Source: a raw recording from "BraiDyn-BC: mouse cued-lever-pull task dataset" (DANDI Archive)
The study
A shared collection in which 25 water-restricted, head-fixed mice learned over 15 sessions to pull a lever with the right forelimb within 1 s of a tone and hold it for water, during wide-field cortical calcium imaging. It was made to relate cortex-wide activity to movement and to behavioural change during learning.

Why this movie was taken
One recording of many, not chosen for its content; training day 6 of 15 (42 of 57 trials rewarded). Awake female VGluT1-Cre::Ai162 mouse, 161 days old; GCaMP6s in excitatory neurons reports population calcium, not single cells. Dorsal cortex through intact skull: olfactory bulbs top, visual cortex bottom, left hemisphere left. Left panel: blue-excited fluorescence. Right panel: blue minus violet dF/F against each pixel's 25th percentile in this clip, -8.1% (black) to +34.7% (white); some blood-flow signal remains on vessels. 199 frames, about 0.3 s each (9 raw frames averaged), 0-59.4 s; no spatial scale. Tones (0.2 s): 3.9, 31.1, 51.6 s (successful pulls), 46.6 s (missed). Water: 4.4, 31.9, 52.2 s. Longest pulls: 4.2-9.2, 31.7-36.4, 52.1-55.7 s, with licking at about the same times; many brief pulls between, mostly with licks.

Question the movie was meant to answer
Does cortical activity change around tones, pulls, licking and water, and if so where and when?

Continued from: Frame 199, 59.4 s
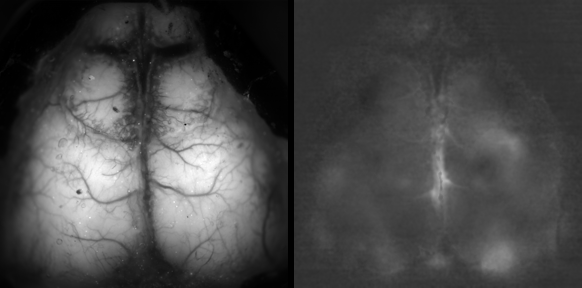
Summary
Excitatory neurons in connected motor, sensory and visual areas moved between a few recurring patterns, reported as pooled GCaMP6s calcium. In the first, frontal and lateral cortex (probably secondary motor and whisker barrel areas) fired brief bursts at 1.8, 25.5, 29.7, 44.7 and 50.1 s. None came with a lever pull, and only the 1.8 s burst came with a lick (2.0 s). Limb cortex rose less than the frontal peak (not at all at 44.7 s), and most bursts collapsed within about 0.6 s. A similar burst at 20.1–20.4 s did coincide with a brief pull. In the second, limb, lateral frontal and anterolateral cortex activated together as rewarded pulls began (peaks near 4.8, 32.4, 52.8 s). Activity then narrowed to limb cortex, about twice as strong on the left, as crossed right-limb feedback would predict. The broad part also appeared with uncued pulls and licks (38.7 s) and with the late pull of the missed trial (48.0 s). In the third, sensorimotor cortex fell below reference while retrosplenial or visual areas became active (13.8, 21.6, 30.9, 45.9 s). Reduced firing and blood inflow probably both shaped these troughs. At 59.4 s a new pull began as sensorimotor cortex recovered.

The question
Partly. Cortical activity clearly changes around pulls: limb, lateral frontal and anterolateral cortex rise within about 0.3 s of the rewarded pulls, peak about 0.6–0.9 s after them, then leave left-biased limb activity during the holds (left about 11–14%, right 6–7%). Most brief uncued pulls also raise limb cortex, but without a left bias, and at 15.9 s a momentary pull without a lick raised medial frontal cortex alone. Water, licking and pulling overlap at rewarded trials; since pulls with licks alone produce the broad pattern, neither tone nor water is needed for it. No tone response could be isolated: all four tones fell in a sensorimotor trough that began before the tone. The missed trial activates the same areas strongly but about a second after the tone, with a pull just too late, and lacks the sustained left bias. Three rewarded trials and one miss cannot establish cause or reveal learning; in the same mouse a day later in training the left bias during holds was in the same direction but smaller.

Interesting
First, large bilateral frontal and barrel bursts arose without pulls and mostly without licks, and paired foci sometimes preceded them (24.3–25.5, 49.8–50.1 s) but faded at 58.2–59.1 s. Similar bursts outside pulls occur in this mouse at rest. In other mice, strong bilateral activity occurs without obvious body movement (PMC6510533), and barrel cortex shows large slow fluctuations when whiskers are still (PMC6331430), so quiet-state activity is as plausible as whisking. The pattern is well supported; its cause is a guess. Whisker and pupil video would test it. All four tones followed such a burst by 1.4–2.1 s, but recordings from this mouse on another day and from other mice did not show this reliably.

Second, visual foci often emerged as sensorimotor cortex fell, on both sides (13.8 s), mainly left (45.9 s) or mainly right (50.7 s). This could reflect competing networks, self-motion signals or rebound excitation. The alternation is moderately certain, but blood volume may exaggerate it. Recording in darkness, with electrodes or a calcium-insensitive fluorophore as control, would help.

Third, the olfactory bulbs tended to brighten about 0.6 s after cortex, as it quieted (3.0, 15.3, 45.6 s), but not consistently: they glowed with limb activity at 39.9 s. Sniffing tied to behavioural state is possible; confidence is low because blood signals could contribute. Simultaneous respiration recording would test it.

